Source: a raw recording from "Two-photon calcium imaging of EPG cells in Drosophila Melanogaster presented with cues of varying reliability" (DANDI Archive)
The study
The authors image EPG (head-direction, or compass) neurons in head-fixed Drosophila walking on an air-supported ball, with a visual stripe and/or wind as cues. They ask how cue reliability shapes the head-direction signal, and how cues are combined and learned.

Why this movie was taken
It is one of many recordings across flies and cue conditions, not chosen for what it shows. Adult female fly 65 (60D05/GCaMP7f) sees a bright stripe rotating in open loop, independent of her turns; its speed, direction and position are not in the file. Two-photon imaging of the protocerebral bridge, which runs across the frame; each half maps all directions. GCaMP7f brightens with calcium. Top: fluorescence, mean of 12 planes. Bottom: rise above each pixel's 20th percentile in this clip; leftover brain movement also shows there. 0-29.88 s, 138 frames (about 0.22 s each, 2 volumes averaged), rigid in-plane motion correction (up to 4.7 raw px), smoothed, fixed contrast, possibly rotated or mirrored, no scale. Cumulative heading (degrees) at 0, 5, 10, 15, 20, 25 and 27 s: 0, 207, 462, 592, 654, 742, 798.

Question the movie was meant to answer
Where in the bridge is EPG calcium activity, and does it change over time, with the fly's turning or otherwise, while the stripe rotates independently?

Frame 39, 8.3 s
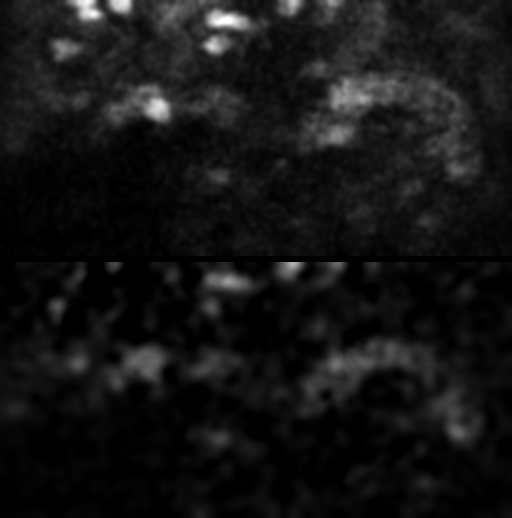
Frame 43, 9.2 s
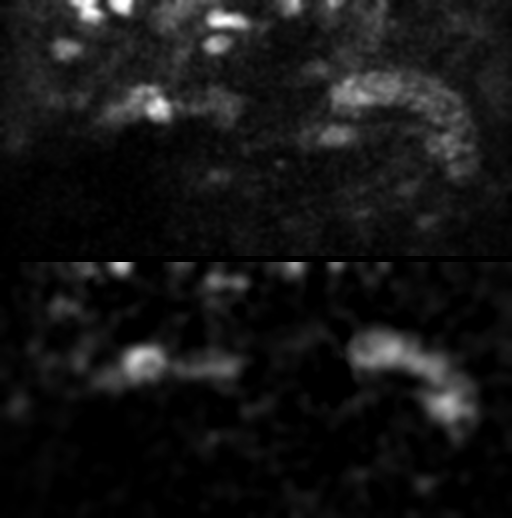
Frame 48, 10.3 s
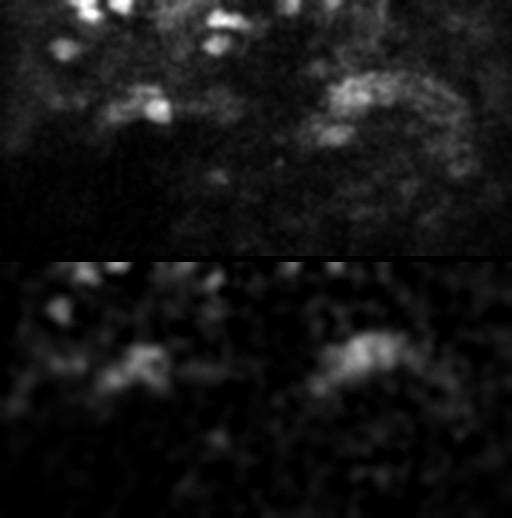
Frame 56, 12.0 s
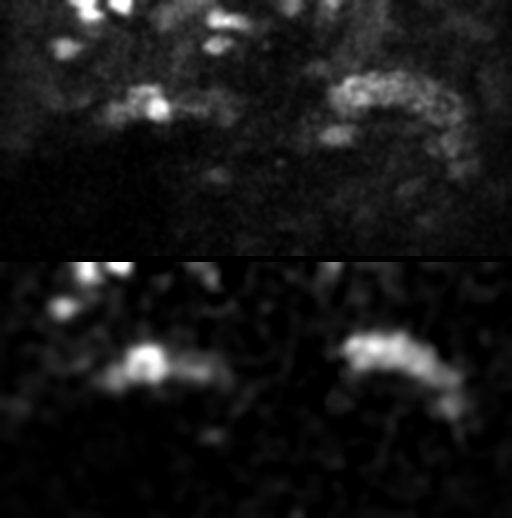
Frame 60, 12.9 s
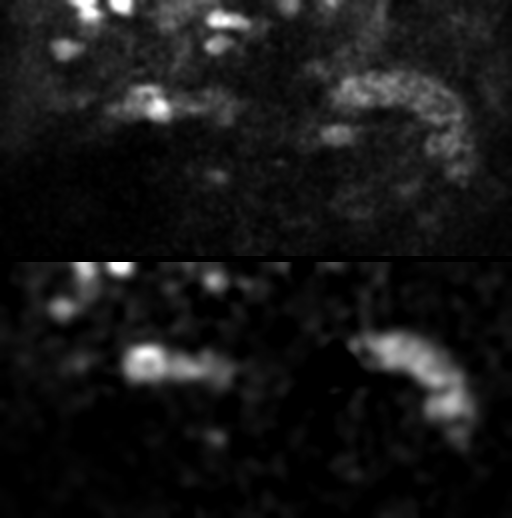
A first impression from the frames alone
EPG bump shuttles over part of the ring while the fly accumulates two turns. The frames show the bump repeatedly at the lateral arch/limb (about 9.4, 13, 17.9, 20.3 and 25.4 s) and returning to the medial arch each time. No complete rotation is seen, although cumulative heading advances about 800 degrees over the 27 s for which it is given. The opposite half exchanges its midline segment and lateral patch in step, so this is probably real bump movement. A compass that integrates turns should circle, and one captured by a steadily rotating stripe should also circle. Bounded back-and-forth suggests partial cancellation between self-motion and the visual pull, an oscillating or reversing stripe, or a preferred sector of the ring. Which one applies is inference.

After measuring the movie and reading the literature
Fly compass swings instead of circling
For about 17 seconds in one recording, while a bright stripe circled a fly and the fly made nearly one full turn, the activity spot in her brain compass swung back and forth over part of its range without circling, perhaps because the stripe tugs on the compass without dragging it all the way round.

Two tests stand against a strong claim. The stripe log is missing, so its role cannot be tested directly; and inside the reported window the rhythm does not beat chance once all protocol speeds are allowed (p = 0.25).

What is seen is narrower. The fly compass is a ring of EPG neurons with one active patch, the bump. Turning should move it around the ring; so should a circling stripe. From about 9 to 26 s the decoded bump stays within 76-282 degrees while heading advances about 330 degrees. None of seven 4-s cycles over the clip nets a full turn, though four net a quarter to three-quarters. The other bridge half moves in step (r = 0.81 high-passed) and residual shifts are under one pixel. Averaging planes and volumes did not hide rotation: the same code recovers seven of seven turns from a synthetic bump.

The first report needs correcting. About one turn, not two, accompanies the cited excursions; the rest came in the first 8 s, when the bump hardly moved. Early and late lateral flashes cross the map's seam, and at 8.7-8.9 s the bump nearly vanishes, so total winding is unknown.

Over the whole clip, excursions average 3.85 s apart and peak at 90 degrees per second, a listed protocol speed, p about 0.01 after correction; a broader test gave 0.24. Support comes from other flies. Fly 68 swings at about 185-187 degrees per second with 11 of 15 cycles netting under a quarter turn, and in a second recording swings for 8 s while standing. Against this, fly 63 nets full turns in 9 of 15 cycles, and this fly's second movie shows no rhythm. The wind-only movie shows none.

Whether the bump moves or two sectors light alternately is unsettled. A strict-period test looks like a cross-fade; a jitter-tolerant one favours passage through the middle of the arch, though with little power.

The best account, inferred and less than even odds, is a stripe that pulls the bump each lap without capturing it. Rivals are an uneven visual map and chance drift. A reversing stripe conflicts with the protocol, and 1 Hz heading shows no matching oscillation.

The paper describes this experiment; its Extended Data Fig. 7 may plot it, but was not available. The nearest paper opened is a model whose bump oscillates between cue and self-motion when the cue is too fast. What remains new, if it holds, is recorded bounded swinging with little net rotation. Stripe logs and full-rate yaw would decide.

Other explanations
1. Uneven visual map: two EPG sectors light alternately, a cross-fade with little true movement. About 0.25. For: standing-wave pattern with flat phases; twice-rhythm test and turn counts; legs of 60-100 deg per frame. Against: jitter-tolerant mid-arch test, gradual travel at 11.8-12.9 and 13.5-15.5 s.
2. Irregular drift of a poorly anchored bump, rhythm by chance. About 0.2. For: in-window p = 0.25, broad p = 0.24, no repeat in the same fly. Against: whole-clip p ~ 0.01; stripe-rate rhythms in other flies.
3. Stripe oscillates or reverses. About 0.03; the protocol describes a cue rotating at set speeds.
4. Yaw itself oscillates. About 0.03; 1 of 27 one-second steps negative. Faster yaw untested.
5. Motion or light leak. About 0.02; z-motion untested.
6. Full rotations missed by sampling, 9-26 s. About 0.02; the code recovers 7 of 7 synthetic turns.

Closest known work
PMC11365315 (opened), nearest: a ring-attractor model of the Drosophila compass that, when the external cue moves too fast, 'fails to closely follow the external cues' and 'oscillates between the two signals'. Same: partial tracking between cue and self-motion. Differs: simulation, much higher speeds, and the modelled bump still advances. Left as new, if the mechanism holds: recorded EPG activity swinging over a bounded range with little net rotation.
PMC12321575 (opened): source; same experiment; no shuttling in the text read.
PMC12724720 (opened): closed-loop and dark tracking, pairing with a rotated cue; no open-loop constant rotation found.
PMC5440168 (opened): P-EN integration; keyword search found no open-loop stripe rotation.
PMC3501266 (abstract only): neural-field pulses that lock to moving stimuli; theory.
PMC10175609 (abstract opening only): optic flow and locust sky compass.

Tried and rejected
Off-bridge background as a stripe clock: contaminated by out-of-focus bridge or inconsistent in phase. Whole-clip winding: unreliable at 8.7-8.9 s, and a synthetic still bump gave a spurious 2.5 turns and travel index -0.42. Turns per cycle as sole evidence: a synthetic cross-fade yields any count from bounded to full turns. Left-half vector phase: noisy, lateral left glomeruli barely visible. Bump against 1 Hz heading velocity: r = -0.14 overall, -0.54 at 8-26 s, too coarse and wrap-sensitive. Timing tests that failed: broad p = 0.24, in-window best-of-six p = 0.25. By-eye direction in rec_15982111: ambiguous at the seam.

